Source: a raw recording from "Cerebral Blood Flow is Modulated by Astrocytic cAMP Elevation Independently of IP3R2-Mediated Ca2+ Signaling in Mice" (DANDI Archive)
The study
Astrocytes wrap the brain's blood vessels. The authors express bPAC, a bacterial enzyme that makes cAMP under blue light, in mouse cortical astrocytes, and ask whether raised astrocyte cAMP changes vessel diameter and whether calcium release through the IP3 receptor type 2 is needed.

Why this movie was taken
It is one of many recordings and belongs to the control group compared with bPAC mice. Female C57BL/6j mouse, 11 weeks, ketamine-xylazine anaesthesia; somatosensory cortex from above, one-photon macroscope, 560 nm excitation. Left: fluorescence of a red astrocyte calcium indicator, brighter when calcium rises; vessels are dark and single cells are not resolved. Right: smoothed change from the first 14 s (mid-grey none, white brighter, black dimmer; -20% to +20%). A 25 ms blue-light pulse is expected at about 14 s, but its time is not stored or clearly visible in this file. The clip runs 0 to 89.4 s, 150 frames about 0.6 s apart, each averaging 3 raw frames; it is an excerpt (raw frames 255-704 of 1600). Bleaching and motion are not corrected; blood volume, movement and bleaching also change brightness. Scale not recorded; the picture may be rotated or mirrored.

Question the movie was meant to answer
Does the astrocyte calcium signal change around a brief blue-light pulse in a control mouse, and if so when and where?

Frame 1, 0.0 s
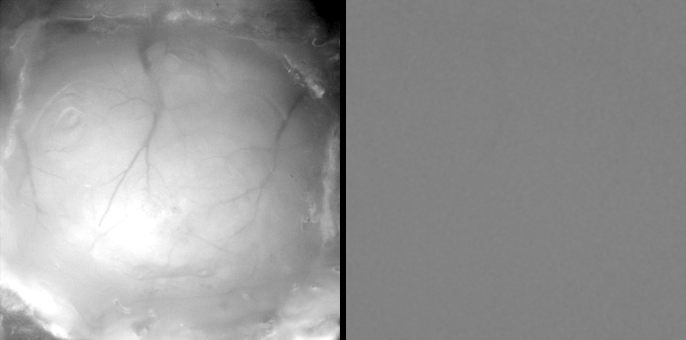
The cortical astrocytes here are resting close to their own baseline: the change map is almost uniformly mid-grey, with no patch of tissue carrying a calcium rise or fall. That baseline includes this frame, so the map shows steadiness, not absolute calcium level.

Astrocytes tile the cortex, and their endfeet wrap arterioles, capillaries and venules. In other work, neuromodulators such as noradrenaline act on Gq-coupled receptors to generate IP3, which opens type 2 IP3 receptors on the endoplasmic reticulum and releases calcium; gap junctions and shared neuromodulatory input can make many cells respond together. Ketamine-xylazine generally dampens this activity, which fits a quiet start.

The indicator's glow is pooled from many unresolved astrocytes and their processes. Branching surface vessels stand out dark, because they lack indicator and their haemoglobin absorbs light. The brightest patch of cortex probably reflects denser expression or uneven illumination, since it has no counterpart in the change map.

The blue pulse expected near 14 s would make cAMP in bPAC-expressing astrocytes. This control animal presumably lacks that enzyme, so the test is whether light alone, or spontaneous activity, shifts astrocyte calcium. Blood volume changes could also alter the signal.

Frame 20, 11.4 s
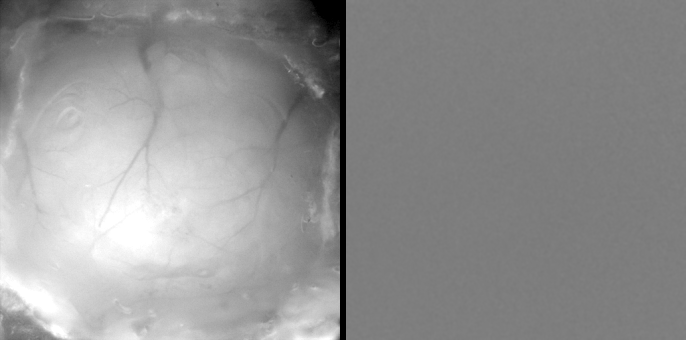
The astrocytes stay quiet through the last seconds before the expected blue pulse: no patch of cortex gains or loses indicator signal, and no wave crosses the tissue. The pooled signal is already sinking slightly, though not evenly: the central cortex is nearly 1% below where it began and the upper margin only about 0.2%. A slow drift in the same direction across the field is more likely bleaching of the indicator, or slightly more light-absorbing blood, than a calcium fall in every astrocyte at once, although the movie cannot separate these.

The surface vessels keep their course and visible width, so no large dilation or constriction accompanies the quiet period. Small calcium events in single astrocytes, or in the fine processes where much of their activity occurs in other work, could still be averaged away here. What the frames exclude is a large, synchronised rise, so one appearing later would stand out against a nearly steady baseline.

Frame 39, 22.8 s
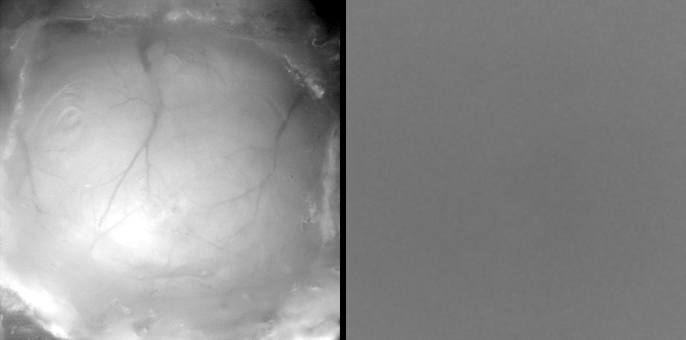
The cortical astrocytes show no calcium rise in the roughly 9 s after the expected blue pulse: the indicator neither steps up near 14 s nor brightens in any patch or travelling front. The pooled signal instead keeps sinking, by now around 2% below baseline over the central cortex and about 1% along its upper margin.

The decline did quicken, but it began to do so at about 10 s, before the expected pulse; it ran near 0.14% per second until 14 s and then eased. The pulse is therefore unlikely to be its cause, unless it came early. Steady bleaching should not speed up by itself, so a small rise in light-absorbing blood, a change in excitation, or a modest fall in resting astrocyte calcium probably adds to it. In other work, stronger blue light dilated arterioles in naive mice under ketamine-xylazine without raising astrocyte calcium (PMC5290324). Here the surface vessels keep their visible width, although capillary blood volume could change unseen.

If the pulse arrived on schedule, light alone has not set off a prompt, widespread calcium release. A slower response, or spontaneous activity, could still follow.

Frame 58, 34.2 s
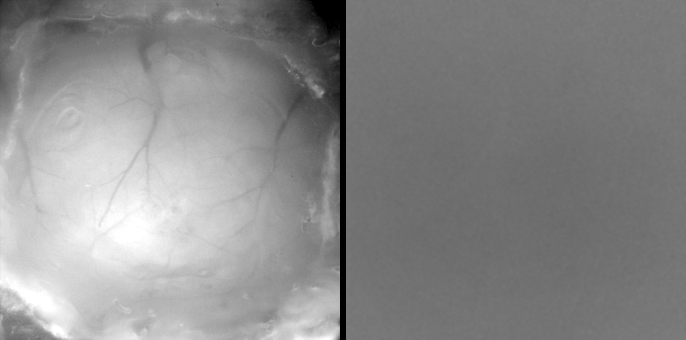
The cortical astrocytes still show no calcium rise about 20 s after the expected blue pulse. No patch brightens and stays bright, and no front spreads through the tissue, so the frames now also argue against a large response delayed by 10 to 20 s.

The pooled indicator signal sinks more slowly now, to roughly 2 to 3% below baseline over the central and lower cortex and little more than 1% along the upper margin. This broad pattern nearly keeps its shape, which favours gradual bleaching over a calcium event, though slow changes in blood volume or resting calcium could contribute.

A faint lighter trace has appeared along the central surface vessel, most clearly near 24 s and 30 s. The vessel has dimmed about 0.2 to 0.35% less than the tissue beside it, which is small but above the earlier fluctuation. The trunk upstream and a separate surface vessel do much the same. A background that does not bleach, weighing more heavily where blood darkens the tissue, or a slight change in vessel blood could produce this, so it is not evidence of endfoot calcium release. The vessels otherwise keep their visible width and course.

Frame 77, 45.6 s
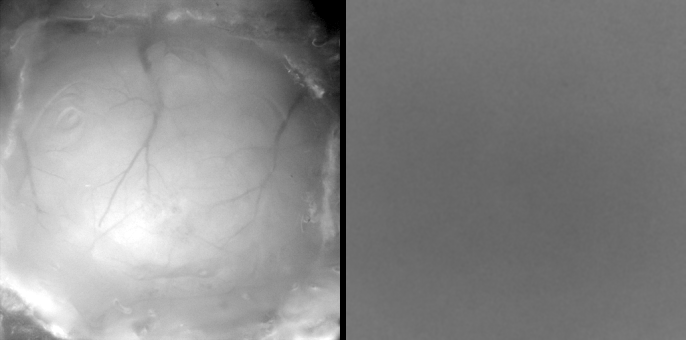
The cortical astrocytes remain without a detectable calcium rise about 30 s after the expected blue pulse: no patch brightens and no front crosses the tissue. The pooled indicator signal keeps easing down, to roughly 3 to 4% below baseline over the central and lower cortex but nearer 1 to 2% along the upper margin.

The loss deepens most where it was already greatest, and it does not reverse. A transient calcium or blood-flow response would be expected to recover, so cumulative bleaching remains the likelier main cause. The contrast between centre and margin need not mean uneven bleaching, because brighter cortex, where the indicator makes up more of the light, should dim by a larger fraction over a constant background. A slow, lasting increase in blood volume or a falling resting calcium could still add to it.

The faint lighter trace along the central vessel waxes near 35 s and 40 s and almost vanishes at 45.6 s, so it still gives no evidence of a building endfoot calcium signal. The surface vessels show no visible change in width, though very small diameter changes would be missed at this resolution.

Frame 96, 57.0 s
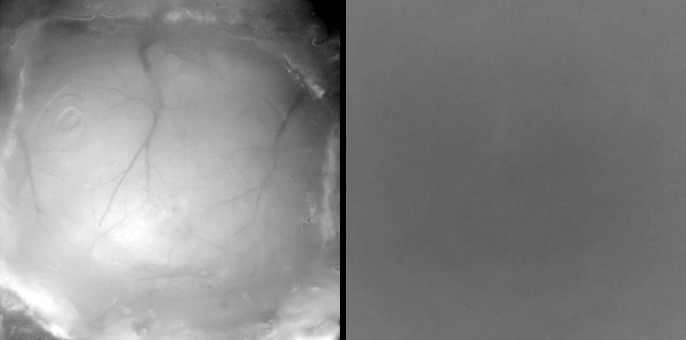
The cortical astrocytes still show no calcium rise about 43 s after the expected blue pulse. Their pooled indicator signal keeps sinking, now at only about 0.05% per second, to roughly 4 to 5% below baseline over the central and lower cortex but only about 2% along the upper margin. The similar pattern and lack of recovery still favour bleaching, with resting calcium or blood volume as possible contributors.

The lighter trace along the central surface vessel returns strongly at about 48 s and then persists through 57 s, when the vessel has dimmed about 0.4% less than the tissue beside it. It remains below its own baseline: it has dimmed less rather than brightened. Its upstream trunk and a separate surface vessel share this, and the average difference has grown roughly in step with the dimming of the tissue. That is what a non-bleaching background over dark vessels would produce. Endfeet releasing calcium, or a small narrowing that reduces absorption by blood, could add to it. No width change is visible and the trace does not spread beyond vessels, so it does not show an astrocyte response.

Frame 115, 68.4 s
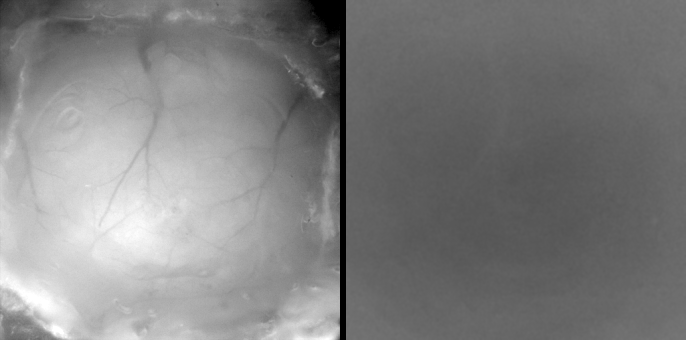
The cortical astrocytes still show no calcium rise about 54 s after the expected blue pulse: no patch brightens and no front crosses the tissue. Instead their pooled indicator signal falls faster from about 60 s, at roughly 0.14% per second compared with 0.05% just before, and reaches about 6% below baseline over the central cortex and 2 to 3% along the upper margin.

The quickened loss has the same broad pattern and does not follow vessel territories. Bleaching under constant light should slow rather than speed up, so something else probably adds to it here: a diffuse increase in light-absorbing blood, a drop in excitation, or a shared fall in resting astrocyte calcium. The single signal cannot tell these apart, and a change starting about 46 s after the expected pulse is hard to tie to that light.

The lighter trace along the central surface vessel weakens by about a quarter near 62 to 64 s, then returns slightly stronger, still below its own baseline. This waxing and waning fits small fluctuations in vessel width or blood content better than a building endfoot calcium signal, but the pooled fluorescence cannot decide between them. The vessels show no clear change in width.

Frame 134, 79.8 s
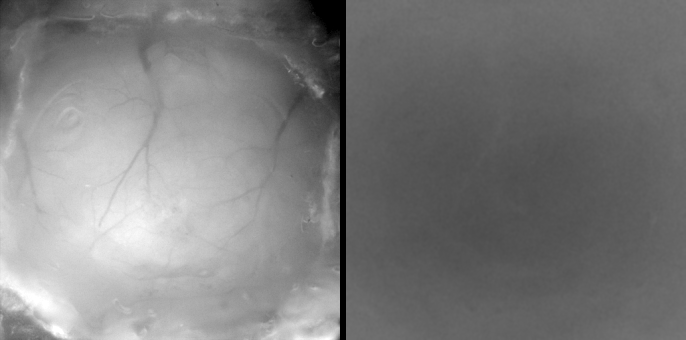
The cortical astrocytes still show no calcium rise about 66 s after the expected blue pulse: no patch brightens and no front crosses the tissue. Their pooled indicator signal keeps falling quickly until about 73 s, then eases to about 0.05% per second, ending roughly 7% below baseline over the central cortex and about 3% along the upper margin. The faster spell has not recovered, so it reads as a lasting shift on top of bleaching, not a brief dip.

The lighter trace along the central vessel is clearest around 70 s and 76 to 78 s, and faint in between. At 76 s it forks with the vessel's branches, which ties it to the vessel rather than to noise. Its trunk and the separate surface vessels wax largely in time with it, whereas dark features outside the vessels do not. Sideways movement or a focus shift alone therefore seems less likely than a rhythm shared by the vessels, such as slow vasomotion or a systemic change in blood content. Endfoot calcium is not excluded, but the trace stays below its own baseline and does not spread, and the vessels show no visible width change.

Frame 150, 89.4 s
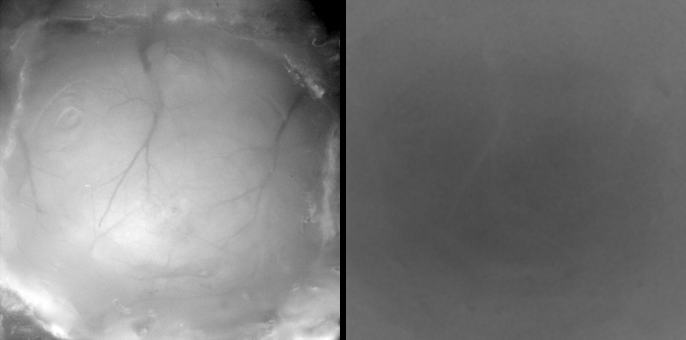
The cortical astrocytes end the clip about 75 s after the expected blue pulse without a detectable widespread calcium rise: no patch brightens and no front crosses the tissue. Their pooled indicator signal sinks slightly further, to roughly 7 to 8% below baseline over the central cortex and 3 to 4% along the upper margin. Bleaching probably explains much of this, but the uneven rate of the fall implies some added change in blood, excitation or resting calcium.

The central vessel's lighter trace fades around 86 to 87 s and is sharp again at 89.4 s along the stem and its longer branch, about 0.6% above the tissue beside it, with other surface vessels following. It stays below its own baseline and the vessel shows no visible width change. A non-bleaching background can explain its slow growth, while shared small changes in blood content or vessel width better fit its waxing. Endfoot calcium remains unresolved.

For this control mouse, then, the frames show no obvious astrocyte response to light alone. Small events in single cells, or a weak, slow rise hidden under the uncorrected decline, could be missed, and the unrecorded pulse time prevents exact alignment.

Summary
Astrocytes tile the cortex and wrap its vessels with endfeet. In other work, IP3 opens type 2 receptors on their endoplasmic reticulum and releases calcium (PMC12293227), and shared neuromodulatory input can recruit many cells together. Here the pooled indicator reports many unresolved astrocytes under ketamine-xylazine, which generally dampens such activity.

The astrocytes were nearly steady from 0 to about 10 s. No upward step, patch or wave followed the expected pulse. Instead their signal sank, to about 2% below baseline at 22.8 s, 3 to 4% at 45.6 s, about 6% at 68.4 s and 7 to 8% at 89.4 s over the central cortex, and about half as much or less along the upper margin. The fall was uneven: it quickened from about 10 s, before the pulse, and again from 60 to 73 s. Bleaching probably explains much of it, but rising blood volume, falling resting calcium or a change in excitation must be considered for the faster spells. From about 24 s the surface vessels dimmed slightly less than their surroundings, increasingly and with slow waxing, without visible width change.

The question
I see no obvious astrocyte calcium rise around the expected pulse in this control mouse. The frames at 11.4 and 22.8 s bracket the pulse and show a decline that had already quickened beforehand, and those at 34.2, 45.6, 68.4 and 89.4 s show no delayed widespread rise. In a bPAC mouse recorded the same way, the central cortex brightened by about 17%, peaking about 10 s after the expected pulse; nothing comparable occurs here. The vessel traces stay below baseline and cannot be assigned to calcium.

The movie answers partly. It argues against a large, synchronised rise, but single-cell events, or weak, slow rises or falls under the uncorrected decline, could be missed. The pulse time, and so its delivery, cannot be confirmed here. One recording cannot represent the control group.

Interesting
First, several surface vessels dim less than the tissue around them, from about 24 s and most clearly late. A constant background of nearly half the tissue brightness, camera offset included, would explain the slow growth, and other control recordings show it too. The vessels also wax largely together every 5 to 8 s, while dark features outside them do not, so slow vasomotion or a systemic blood change is my guess for the rhythm. I am fairly sure of the pattern and less of its cause. Two-photon imaging of endfeet and vessel diameter, with a calcium-insensitive red reference, could separate these.

Second, brighter cortex loses a larger fraction of its signal. The same constant background would produce this without uneven excitation, if indicator signal falls by a similar share everywhere. My confidence is moderate. Measuring background in tissue without indicator would test it.

Third, the decline speeds up twice, which bleaching under steady light should not do, and a second recording of the same mouse fell less than half as far. Blood volume, resting calcium and excitation are all candidates, and I cannot choose. Haemoglobin reflectance imaging, a record of lamp power and a repeat without a pulse would help.

